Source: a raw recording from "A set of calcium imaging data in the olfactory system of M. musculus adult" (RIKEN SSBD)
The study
In vivo two-photon GCaMP imaging at several levels of the olfactory system, comparing activity during nasal airflow (natural breathing, artificial sniffing or continuous flow) and during odors at several dilutions.

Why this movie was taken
One trial of a series pairing two odors (acetophenone, guaiacol) with periodic or continuous airflow. The labels are read as acetophenone 1:100 with periodic airflow, one artificial sniff per 0.6 s; two trials carry this description. It shows the olfactory bulb of a living adult mouse with GCaMP (variant not recorded) in mitral/tufted cells, inferred to be their dendrites in glomeruli. Both panels show the same 509 x 24 µm strip, 0.66 µm per pixel. Top: fluorescence in gray, lightly smoothed. Bottom: dF/F against the mean of 47-52 s, blurred; black no change, red +30%, yellow +80%, white +150% or more, blue -25%, cyan -50%. The 207 frames, 0.106 s apart (each the mean of 3 scans), cover 47.0 to 68.8 s of a 76 s recording. Stimulus times are not recorded; odor onset near 54 s is inferred from other trials, and offset is unknown. There is no motion or bleaching correction, and detector offset is not subtracted. It was not selected for its content and may be uneventful.

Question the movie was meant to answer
Does calcium signal in different parts of the strip change around odor delivery under periodic airflow, and if so where, when, in which direction, and with any sniff-related rhythm?

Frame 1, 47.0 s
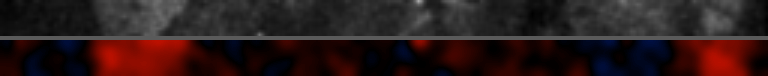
The strip crosses the glomerular layer of a living mouse's olfactory bulb, where sensory neurons expressing the same odorant receptor converge on shared glomeruli. There they release glutamate onto the apical dendritic tufts of mitral and tufted cells, while periglomerular and short-axon cells provide inhibition. GCaMP in the mitral/tufted cells reports calcium entering with synaptic drive and spikes, so each glomerulus should brighten or dim largely as a unit. In other work, sensory neurons are sensitive to airflow pressure, the main origin of nasal breathing rhythms in the bulb [PMC8007577], so sniffing alone can pace some glomeruli. This trial asks how acetophenone, combined with one artificial sniff every 0.6 s, changes that ongoing activity.

No odor is expected yet, but the bulb is not uniformly quiet. Two bright territories, one about 60 µm wide and a narrower one near the opposite end, both probably glomerular tufts, sit roughly 20% above their own 47–52 s mean. Because that mean includes this moment, the elevation implies that their calcium is lower at other times in the baseline; they may be caught near a sniff-driven peak, or in a slower spontaneous fluctuation. The tissue between them, including a broad region about 80 µm across beside the narrower territory that is just as fluorescent, stays near its mean with only weak, patchy deviations that could be noise.

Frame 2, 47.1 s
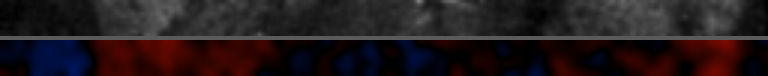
Calcium in the mitral/tufted tufts of both glomerular territories is falling together: each loses about half its excess in a tenth of a second, from about 18% to 8–9% above its baseline mean. If both are leaving a sniff-driven peak, sensory input has paused between sniffs and calcium is being pumped out of the dendrites. The matched rate suggests that input to the two glomeruli pauses at about the same time.

The decline is fast for GCaMP, whose fluorescence usually outlasts the calcium itself, but the tissue holds its place to a small fraction of a micrometre, so sideways brain movement does not explain it; a slight focus change remains possible. Weak elevation, about 7%, now appears on the mid-strip side of the wide territory, while dim tissue at the strip's end beyond it is about 5% below its mean. These small shifts could be noise and do not establish recruitment or inhibition. One step cannot show a 0.6 s rhythm; a repeated rise would.

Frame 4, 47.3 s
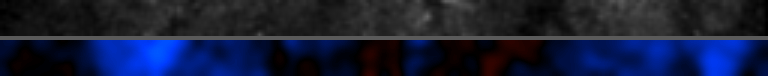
Calcium is clearing from the mitral/tufted tufts of both glomerular territories, which have crossed their baseline means together. The wide territory drops from about 8% above its mean to roughly 20% below, and the narrow one from about 9% above to nearly 20% below, so the two keep step throughout. The broad region beside the narrow territory also falls, to around 10% below, whereas mid-strip tissue shows only patchy, changing deviations.

This shared swing probably reflects a pause in airflow-driven sensory input, with calcium extrusion outpacing new entry; periglomerular inhibition could speed the fall but cannot be isolated here. Dropping below the mean need not mean active suppression, because that mean averages peaks and troughs. Small mid-strip structures hold their place, so sideways brain movement does not account for the decline; slight focal movement remains possible. About 0.3 s of falling would fit half a 0.6 s sniff cycle, but no rebound has been seen yet.

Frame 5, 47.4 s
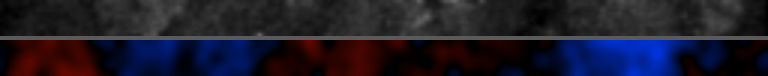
The mitral/tufted tufts of the two glomerular territories are regaining calcium, the rebound the sniff-cycle idea lacked. Both climb by about 15 percentage points in a tenth of a second, the wide one from about 20% to 6% below its mean and the narrow one from 18% to about 2% below. The broad region between the narrow territory and mid-strip does the opposite, deepening from about 11% to 15% below, so it is still clearing calcium when its neighbours have begun to refill.

Neighbours moving in opposite directions argue against a uniform focus or brightness change, though small local movement remains possible. The region is probably a separate glomerulus in a later phase; in other work, sensory input locks to sniffing and bulbar inhibition may sharpen its timing [PMC7378796]. Dim tissue at the strip's end beyond the wide territory rises to about 8% above its mean, perhaps another glomerulus or noise. A trough near 47.3 s fits a 0.6 s cycle, predicting a peak around 47.6 s.

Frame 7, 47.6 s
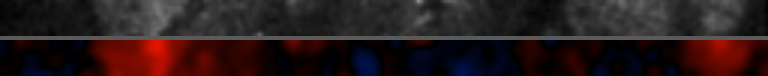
The mitral/tufted tufts are taking in calcium again, and the peak predicted for about 47.6 s has arrived. The wide glomerular territory climbs from about 6% below its mean to roughly 16% above within a tenth of a second, then gains only a little more. The narrow territory rises just as abruptly to about 14% above and levels off. A steep rise followed by a plateau suggests a brief, synchronous burst of sensory input, probably driven by airflow since no odor is expected yet.

The broad region beside the narrow territory also turns upward, but recovers more gradually, from about 15% below its mean to near it. This supports a separate glomerulus on a later phase, through slower input or local inhibition. Tissue on the mid-strip side of the wide territory also lags, ending about 7% above its mean.

High signal at 47.0 s and again now fits a 0.6 s cycle, though breathing-linked movement could share that period. The weak elevation at the strip's dim end has faded while the territories filled, so that tissue may lead them within the cycle; one passage is too little to separate this from noise.

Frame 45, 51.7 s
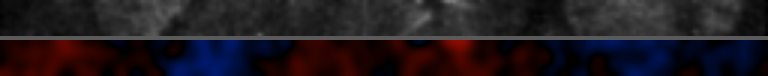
The mitral/tufted tufts are still following a 0.60 s baseline rhythm, with no lasting gain or loss of activity. In the latest cycle, calcium in the wide and narrow glomerular territories again peaks about 15–17% above their means and sinks about 20% below, similar to the first cycle. Neither rhythm appears before odor in the matching trial with continuous airflow, so the sniff pulses themselves drive it.

The broad region beside the narrow territory is rhythmic too, with a less constant amplitude. Its latest peak comes about 0.1 s after theirs, about 17% above its mean, and it stays elevated while both territories fall below theirs, strengthening the case for a separate, later glomerulus. Tissue on the wide territory's mid-strip side also lags by about 0.1 s. Different input latencies or inhibition probably set this order.

The dim end's elevation, about 7–12%, recurs about 0.14 s ahead of the wide territory's peaks, with weak mid-strip elevation in the same phase, so it is cycle-locked rather than noise. It could be early-phase neuropil or slight pulsatile movement in depth.

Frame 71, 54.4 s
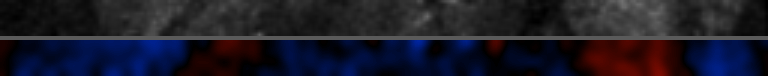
The glomeruli are still paced by the sniff cycle, and no odor-evoked rise has emerged at the inferred onset near 54 s. Over the latest cycle, the wide and narrow territories fall to about 15–18% below their means at 53.9–54.0 s, jump above them within 0.1 s, peak near 12–18% above at 54.2 s, and are about 8% below again now. That stays within the baseline range, so acetophenone may not have reached the epithelium yet, or these glomeruli may respond weakly.

The tissues keep a fixed order. The dim end rises first at 54.0 s, then the two territories, then the wide territory's mid-strip flank at 54.3 s. The broad region beside the narrow territory stays on a plateau about 9% above its mean from 54.2 s to now, while its narrow neighbour is falling. Its level is within its baseline peaks, so it is probably late-phase, airflow-driven input rather than an odor response. Because the dim end again leads, cycle-locked activity or movement explains it better than random noise.

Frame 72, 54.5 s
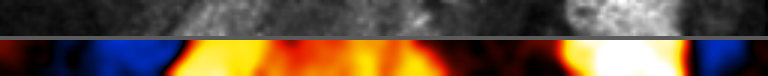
Odor has very probably arrived: within about 0.1 s, selected groups of mitral/tufted tufts take in far more calcium than in any cycle described so far. The late-phase glomerulus beside the narrow territory jumps from about 9% above its mean to roughly 150% or more. The wide territory's mid-strip flank leaps from weakly elevated to about 80–100%, and adjoining mid-strip tissue from slightly below its mean to about 40–80%. Such abrupt, sharply bordered brightening suggests near-synchronous sensory input recruiting separate glomeruli, probably sensitive to acetophenone, rather than movement.

The wide and narrow territories instead sit 11–14% below their means, within their usual sniff trough, so odor inhibition is not shown. Their airflow drive apparently does not predict odor sensitivity. The tissue between mid-strip and the strongest responder stays near its mean.

The flank now looks like a separate glomerulus from the wide territory. Later cycles must show whether sniffs pace these responses.

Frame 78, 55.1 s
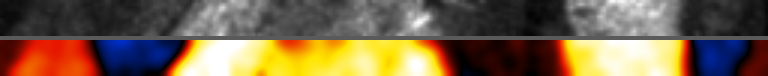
The odor response has become rhythmic: mid-strip mitral/tufted tufts reach about 80–110% above their mean at 54.6 s, clear almost all of that by 55.0 s, then refill to similar levels within 0.1 s, about 0.6 s after the first burst. This is probably a second pulse of acetophenone.

The flank glomerulus peaks at 150% or more, falls only to about 110%, and then rises again to about 140%. The late-phase glomerulus saturates the scale until about 55.0 s and has declined only to about 135%, without rebounding. Prolonged receptor input or slower calcium clearance could explain this carry-over; its next rise may simply come later.

The wide and narrow territories keep their rhythm but peak higher, about 27–30% above their means at 54.8 s against 14–17% before odor, and sink only to 8–9% below. Acetophenone may therefore add to their airflow drive, or light from bright neighbours may contribute; it has not suppressed them. The dim end beyond the wide territory jumps to about 35%, well above its earlier early-phase rises, perhaps a newly recruited glomerulus that needed a second odor pulse.

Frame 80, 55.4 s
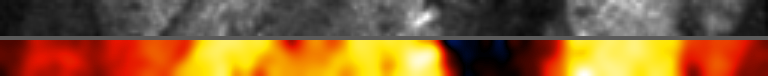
The odor-driven tufts begin to clear their second burst of calcium just as the airflow-driven tufts reach their peak, so the two sets are staggered within one sniff cycle. The mid-strip tufts peak near 55.2–55.3 s, reaching 150% or more in places, then drop to about 50–80% in their middle. The flank glomerulus falls from about 135% to 90%. A brief rise followed by rapid clearing resembles the first burst, supporting pulse-by-pulse odor input.

The wide and narrow territories cross from about 8% below their means to 15–20% above in one step, then reach about 35%, roughly 0.1–0.2 s behind mid-strip. That is twice their baseline peak and slightly above the last one, so acetophenone may add to airflow drive, though light from bright neighbours could contribute. The dim end is already easing from about 45% to 25%, keeping its early phase.

The late-phase glomerulus keeps sinking, to about 100%, with no second rise. A merely delayed rebound now looks less likely; prolonged, perhaps adapting, input fits better.

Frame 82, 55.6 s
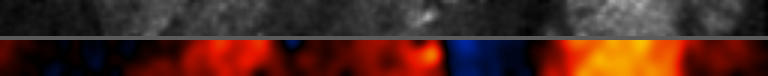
The mitral/tufted tufts are now clearing calcium across all the responding glomeruli, the expected pause before another odor pulse. Mid-strip tufts fall from about 50–110% to about 10%, with 30% left in the compact bright structure. The flank glomerulus drops from about 90% to 25%, far below its 110% trough after the first burst. Slow calcium clearance therefore cannot by itself explain that earlier carry-over; the first burst probably brought longer input, now shortened by receptor adaptation or inhibition.

The late-phase glomerulus also falls faster, from about 100% to 55–60%, but remains the most elevated. Among the airflow-driven territories, the wide one falls first, to near its mean, while the narrow one holds its peak for another 0.1 s before dropping to about 12%. They were almost exactly in phase before odor, so the odor may be prolonging the narrow territory's input slightly.

The tissue between mid-strip and the late-phase glomerulus dips 5–10% below its mean, mostly at its mid-strip edge. It dipped similarly after the first burst, so this is a cycle trough; lateral inhibition is possible, but this small a change could also be movement.

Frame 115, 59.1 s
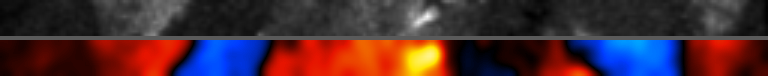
The odor response has split: mid-strip mitral/tufted tufts still fire a calcium burst with each odor pulse, but the flank and late-phase glomeruli, among the strongest early responders, have fallen silent. Both cross below their baseline means at about 56.1–56.2 s, after under 2 s of odor, and keep sinking until about 57.5 s. They now rest about 25–30% below, deeper than their baseline troughs, with only 2–3% of rhythm left. Mid-strip tufts still swing from near their mean at 58.6 s to about 120% at 58.8–58.9 s, with no decline from pulse to pulse.

The sharp borders and still-cycling neighbours argue against bleaching or general movement. Probably strong, prolonged drive has adapted their sensory neurons or inactivated their sodium channels by depolarization, as proposed at high odor concentrations [PMC6045664]; either would also remove airflow-driven input. Local inhibition of mitral/tufted cells or sensory terminals could produce the same silence.

The wide and narrow territories still cycle, reaching about 30% and 20%, above their pre-odor peaks although their bright neighbours are silent, so scattered light cannot be the whole reason. The dim end now peaks near 40–55%, in phase with mid-strip, supporting an odor-responsive glomerulus there.

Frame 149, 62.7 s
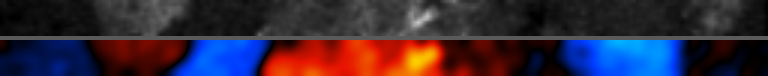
Odor delivery probably ends near 60.4 s, and the bulb reorganizes within one cycle. Mid-strip mitral/tufted tufts peak at about 120% at 60.0 s, miss the burst due near 60.6 s, dip to about 12% below their mean, and burst again at 61.0 s. The wide and narrow territories pulse without interruption at 60.2, 60.8 and 61.4 s, so the sniff was not delayed. Instead mid-strip has changed phase: its bursts led the wide territory's peaks by about 0.15 s and now follow them by about 0.25 s. In the matching continuous-airflow trial the mid-strip bursts stop for good at this time, so the later ones need sniff pulses, which probably carry residual acetophenone.

Other tissue changes at the same moment. The dim end fires one last burst, about 35% at 60.6 s, then falls silent. Tissue between mid-strip and the late-phase glomerulus rises to about 30% at 60.9–61.1 s, then fades, perhaps an off-response released from inhibition or a response to the residual odor. The wide territory's peaks fall from nearly 30% to 15%, about its pre-odor size, and the narrow one's from about 24% to 2%, below its pre-odor 14%, so the added odor drive is gone and the narrow glomerulus is adapted or inhibited.

The flank and late-phase glomeruli remain silent, about 28% and 35% below, so their silence outlasts delivery by at least 2 s.

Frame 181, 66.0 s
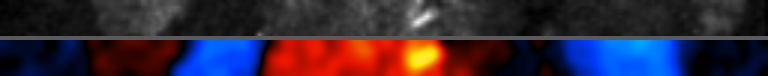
The bulb stays in a divided state, but the drive to mid-strip is waning. Mid-strip mitral/tufted tufts still take up calcium on each sniff, with peaks falling from about 115% at 62.8 s to 87% at 65.8 s and troughs near their mean. They keep the late phase adopted around 61 s, peaking about 0.27 s after the wide territory, so the two now fill in nearly opposite halves of the cycle. If acetophenone delivery ended near 60.4 s, residual odor carried by each sniff is probably clearing from the nose or tubing, though slow receptor adaptation would look the same.

The flank and late-phase glomeruli show no recovery or clear rhythm, holding at about 28% and 30–36% below baseline, and the dim end remains slightly below its mean. This plateau weakens progressive bleaching or drift as the explanation. Sustained depolarization block, receptor adaptation or inhibition all remain possible, but whichever it is outlasts the probable end of delivery by more than 5 s.

The wide territory still swings from about +15% to −20%, close to its pre-odor range. The narrow one's peaks creep back from about 2% to 8% above its mean, a partial recovery of its airflow-paced input.

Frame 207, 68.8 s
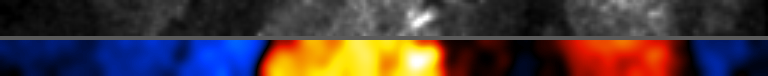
The late-phase glomerulus is coming out of its silence, and its mitral/tufted tufts again take up calcium on each sniff. Recovery begins with a small burst at 67.0 s, still 11% below its mean, and builds over successive cycles: about 5% below at 67.7 s, 17% above at 68.3 s and 30% above now, sinking to about 25% below in between. Before odor it peaked about 0.1 s after the wide territory; now it peaks about 0.3 s after, together with mid-strip. It has therefore not simply regained its airflow rhythm; residual odor is probably driving it. This recovery rules out bleaching as the cause of its silence.

Mid-strip tufts still swing from near their mean at 68.6 s to about 75–80% at their peaks, a little lower than before. A falling odor concentration could release sensitive sensory neurons from depolarization block while some odor still excites them; relief of inhibition or recovery from adaptation would look similar. The flank glomerulus remains about 25–28% below baseline without rhythm, so recovery is glomerulus-specific, and the matching acetophenone trial shows the same contrast. The dim end stays low. The wide and narrow territories keep their nearly opposite-phase, airflow-paced rhythm, reaching about 18% and 7% at 68.6 s.

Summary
Airflow and odor drive sensory input into glomeruli, where GCaMP reports calcium in what are probably mitral/tufted tufts. From 47.0 s, the wide and narrow territories already cycled every 0.60 s, roughly +15% to −20% around their means; in the matching continuous-airflow trial this rhythm is absent, so sniff pulses drive it. The flank and a broad late-phase glomerulus peaked about 0.1 s later. At about 54.5 s odor probably arrived: the late-phase glomerulus, the flank and mid-strip tufts rose abruptly, by about 50% to over 150%. Mid-strip then burst to about 120% with each odor pulse, and the dim end joined one cycle later. The flank and late-phase glomeruli fell below baseline at about 56.1–56.2 s and settled 25–35% below it with almost no rhythm.

At about 60.4 s odor delivery probably ended. Mid-strip missed one burst, then resumed at 61.0 s in a new phase, while the airflow rhythm of the wide territory continued unshifted. The dim end fell silent after one last burst, tissue beside mid-strip rose transiently to about 30%, and the wide and narrow territories lost their odor-period gain. Mid-strip bursts then weakened by about a third, and from 67.0 s the late-phase glomerulus recovered in step with them, while the flank stayed silent.

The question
Yes: calcium changes by place, time and direction, and the movie answers this clearly. At 47.0 and 47.6 s, the wide and narrow territories peak one 0.6 s cycle apart before odor. At 54.5 s, the flank, mid-strip and late-phase glomerulus rise sharply. By 59.1 s, the flank and late-phase glomerulus are below baseline while mid-strip stays active. Around 60.4–61.0 s, the pattern switches again. At 68.8 s, mid-strip and the recovering late-phase glomerulus are raised.

The cause is answered only partly. Stimulus times are not recorded, but onset near 54.5 s and offset near 60.4 s are supported by the matching continuous-airflow trial, where mid-strip bursts occur only between those times. The second acetophenone trial with periodic airflow repeats the whole sequence. Neither separates adaptation, inhibition and depolarization block.

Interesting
1. Two strong early responders fall silent within 2 s of odor onset, and only the late-phase one recovers, starting more than 6 s after probable offset. Depolarization block, as proposed for sensory neurons at high odor concentration [PMC6045664], or adaptation could explain this; so could inhibition. I am confident in the pattern, which repeats in the second trial, not the mechanism. In the guaiacol trial the flank is barely affected, so its silence depends on the odor. Imaging sensory terminals alongside mitral/tufted tufts across dilutions, with odor concentration measured, would help.

2. Mid-strip changes phase at odor offset. During odor its bursts lead the wide territory's peaks by about 0.15 s; afterward they follow by about 0.27 s, nearly opposite, with one burst missing between. The airflow rhythm never pauses, so this is not a delayed sniff. Bursts after offset need pulsed airflow, since they vanish under continuous flow; residual odor carried on a different part of the sniff cycle is my guess. The timing is firm. Recorded airflow and odor concentration at the nose, or a vacuum purge at offset, would test it.

3. Tissue between mid-strip and the late-phase glomerulus rises to about 30% for a few tenths of a second at 60.9–61.1 s, then fades over about two seconds, and the dim end starts and stops one cycle after mid-strip. Rebound from inhibition or slower, weaker receptor input could explain these; both features also occur in the second acetophenone trial. The events are clear, their cause is speculative. Blocking GABA receptors locally would test it.

